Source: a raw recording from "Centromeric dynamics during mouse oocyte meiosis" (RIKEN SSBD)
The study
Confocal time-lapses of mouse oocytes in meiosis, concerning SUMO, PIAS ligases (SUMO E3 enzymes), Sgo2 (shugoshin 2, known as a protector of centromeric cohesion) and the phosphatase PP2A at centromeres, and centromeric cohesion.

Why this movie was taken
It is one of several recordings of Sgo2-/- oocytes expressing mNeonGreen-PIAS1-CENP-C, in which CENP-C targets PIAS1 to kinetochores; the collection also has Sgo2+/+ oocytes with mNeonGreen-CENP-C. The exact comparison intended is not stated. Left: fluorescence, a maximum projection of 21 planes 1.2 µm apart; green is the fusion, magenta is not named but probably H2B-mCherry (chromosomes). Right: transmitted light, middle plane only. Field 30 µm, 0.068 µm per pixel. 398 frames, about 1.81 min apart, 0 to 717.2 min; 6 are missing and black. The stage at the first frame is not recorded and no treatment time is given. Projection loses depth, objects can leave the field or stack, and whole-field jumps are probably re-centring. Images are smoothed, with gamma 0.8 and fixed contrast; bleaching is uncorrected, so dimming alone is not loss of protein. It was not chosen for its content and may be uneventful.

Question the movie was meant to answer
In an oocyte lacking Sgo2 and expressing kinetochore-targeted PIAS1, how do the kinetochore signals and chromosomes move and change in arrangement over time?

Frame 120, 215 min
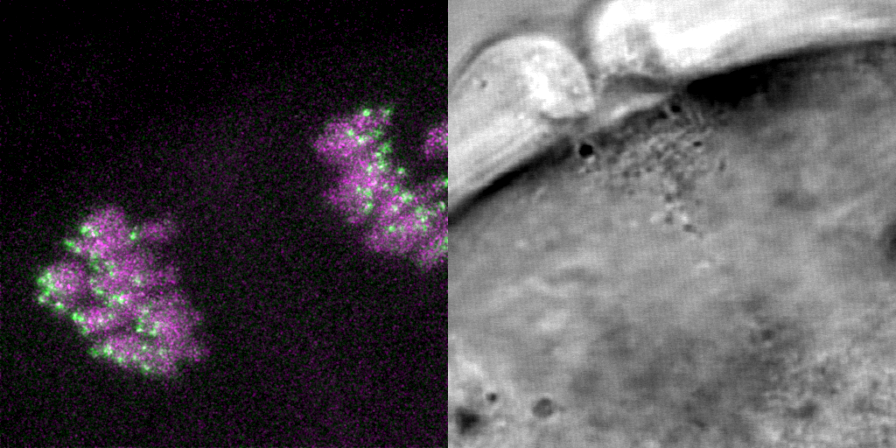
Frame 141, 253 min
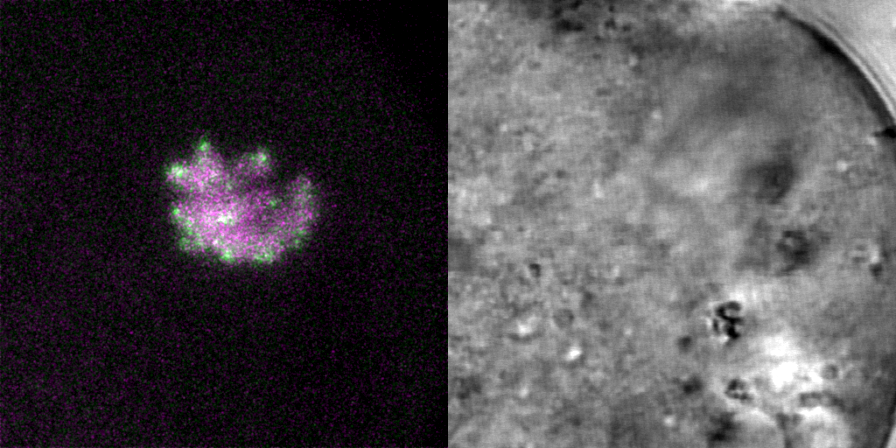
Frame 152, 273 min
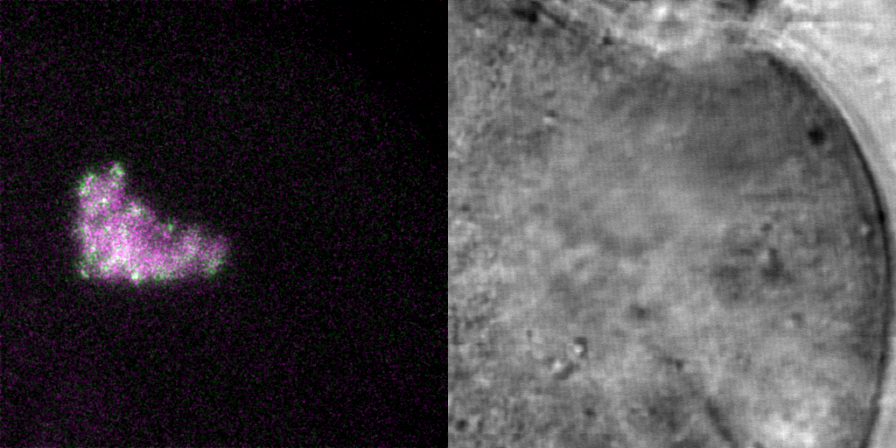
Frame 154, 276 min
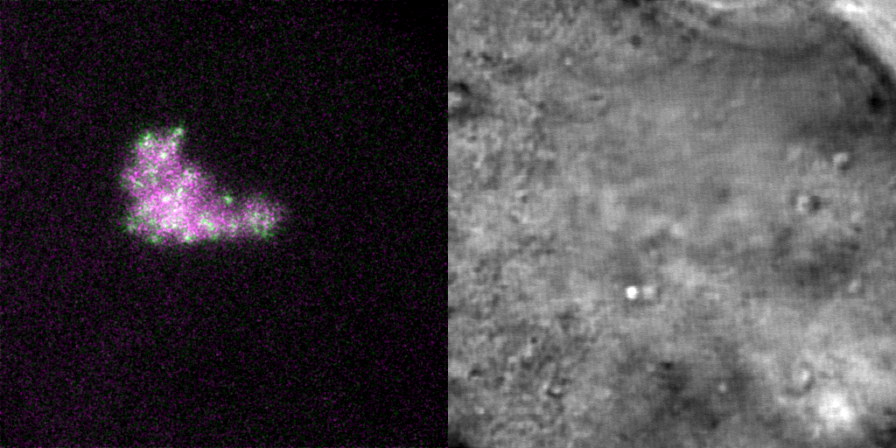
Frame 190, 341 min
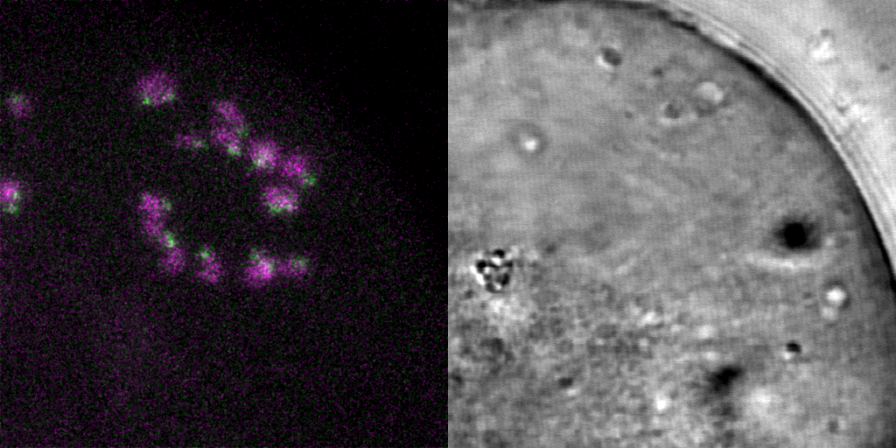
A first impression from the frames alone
A cluster stable for over an hour breaks into many small bodies within about 20 min. Frames: the set stays one mass until about 289 min, then spreads across almost 30 µm by 309 min. About 30 chromatin peaks are separable at 307 to 311 min, above 20 sister pairs, and many are short rods with one terminal focus. Established: loss of Sgo2 leaves centromeric cohesin unprotected in meiosis I. Inference: sisters were probably parted earlier but clumped, and the sudden spread reports a new force (meiosis II microtubules) or loss of clumping rather than the moment of cohesin cleavage. Late cleavage remains possible.

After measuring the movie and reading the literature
Loose chromatids scatter on schedule after first division
In all three mouse eggs lacking the cohesion protector Sgo2 where the moment could be filmed, chromosomes clumped for over an hour after the first division and then scattered as mostly single-kinetochore pieces about 72-90 minutes after that division began, at about the time a chromosome-wide signal switched off.

What could not be tested comes first. There is no microtubule label, no cohesin stain, no cell-cycle reporter and no Sgo2-/- oocyte with plain CENP-C. The force that scatters the chromosomes, the moment cohesion ends and any PIAS1 effect are therefore inferred.

The observation is real. After anaphase I this oocyte keeps its chromosomes as one tight clump in the egg cytoplasm. A first body leaves at 287-289 min, and by 309 min the set spans about 30 µm, the whole field. Projection can hide earlier parting inside the clump, but neither it nor re-centring can make a set spread, and no frames are missing. The count of about 30 chromatin peaks is weak evidence, because the detector overcounts intact pairs in another movie. Most small isolated bodies carry one kinetochore focus, but in this movie only 35 of 60 do.

The event is regular. It occurs in 3 of 3 mutants with the transition in view, with the hull growing at 72-90 min after anaphase onset depending on oocyte and threshold. A diffuse green signal on chromatin switches on at anaphase and half-falls at 74-85 min, close to dispersal. One wild-type oocyte with plain CENP-C shows the fall at 83-85 min, in its polar-body set while still clumped. My earlier impression that signal loss comes first does not survive a lower hull threshold, so I claim coincidence only. In that wild-type oocyte the egg set is loose by about 101 min and forms a compact plate; its own release was out of view.

The simplest reading is that dispersal marks passage from telophase I towards meiosis II, and that Sgo2 loss decides what emerges. This partly supports the first reader: sisters were probably parted earlier. Focus spacing in anaphase I fits, with no clear pairing in four mutants and pairing in one control (0.94-1.08 against 0.86), but it is crowded, has one control, and this oocyte's 0.94 leans the other way. Late cohesin loss is not excluded.

The outcome is known: sisters are reported to fall apart in meiosis I without Sgo2, with single chromatids on spreads, and scattering in REC8-depleted eggs needs dynamic microtubules. Only the live timing is left as possibly new, and the source paper, which could not be reached, may already contain it. I score it as a clear example of a known defect.

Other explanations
1. Cohesin lost only at dispersal (about 20%). For: single bodies become visible only then; the focus-spacing test has one control, a different fusion and crowding, and L2's 0.94 leans towards pairing. Against: Sgo2 loss is reported to free sisters in meiosis I. Not excluded.
2. New microtubule force versus release of clumping. Not separable here, and the order of signal fall and spread depends on threshold. REC8-depleted metaphase II eggs need dynamic microtubules to scatter, so force is expected.
3. PIAS1-CENP-C contributes (about 10%). No matching control exists. Single chromatids are reported in Sgo2 loss without it.
4. Imaging artefact (<2% for the dispersal). Projection can merge bodies in the clump and hide earlier parting, but cannot make a set spread to 30 µm; black frames, drift and re-centring do not either.
5. Phototoxicity (<5%): the event is time-locked to anaphase in 3 of 3.

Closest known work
Nearest: PMC5612927 (opened, passages) states that in Sgo2 knock-outs sisters fall apart in anaphase I and oocytes enter meiosis II with all sisters separated. Same outcome. Left as new: only the live timing of clump release relative to anaphase and to the diffuse chromatin signal.
PMC3816256 (opened, passages): Sgol2-deleted oocytes, single chromatids scored on spreads after polar body extrusion. Same genotype class and outcome; fixed for this point.
PMC9858517 (opened, passages): chromatids scatter after REC8 depletion at metaphase II, driven by microtubule dynamics and limited by F-actin. Similar scattering; different trigger and stage.
PMC8629431 (opened, passages): live imaging of chromosomes without centromeric REC8 giving single chromatids after meiosis I. Different perturbation.
PMC8013787 (opened, passages): dyads become single chromatids on activation from metaphase II. Different stage.
PMC7617652 and PMC12436617: search abstracts only, not opened.

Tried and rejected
That signal loss precedes dispersal by about 4 min: withdrawn, since it reverses with a lower hull threshold in 2 of 3 oocytes. Chromatin peak count as proof of more than 20 bodies: rejected, since it gives 42-50 on about 20 pairs. Raw nearest-focus distance: density-confounded, replaced by comparison with random placement; the metaphase I control gave 1.10. L4 hull >1.8x and >2.5x (112 and 130 min) lag because the set sits at field edges; reported but not used. Signal fall as bleaching: rejected, since the ratio rises then returns. The ratio does depend on brightness (dim/bright pixels 0.75/0.63 in L2 plateau), and detached bodies read higher than the main mass at first (0.55 vs 0.45 at 81 min), so sizes are not protein amounts. Control crescent as egg set: rejected, it is in the polar body.

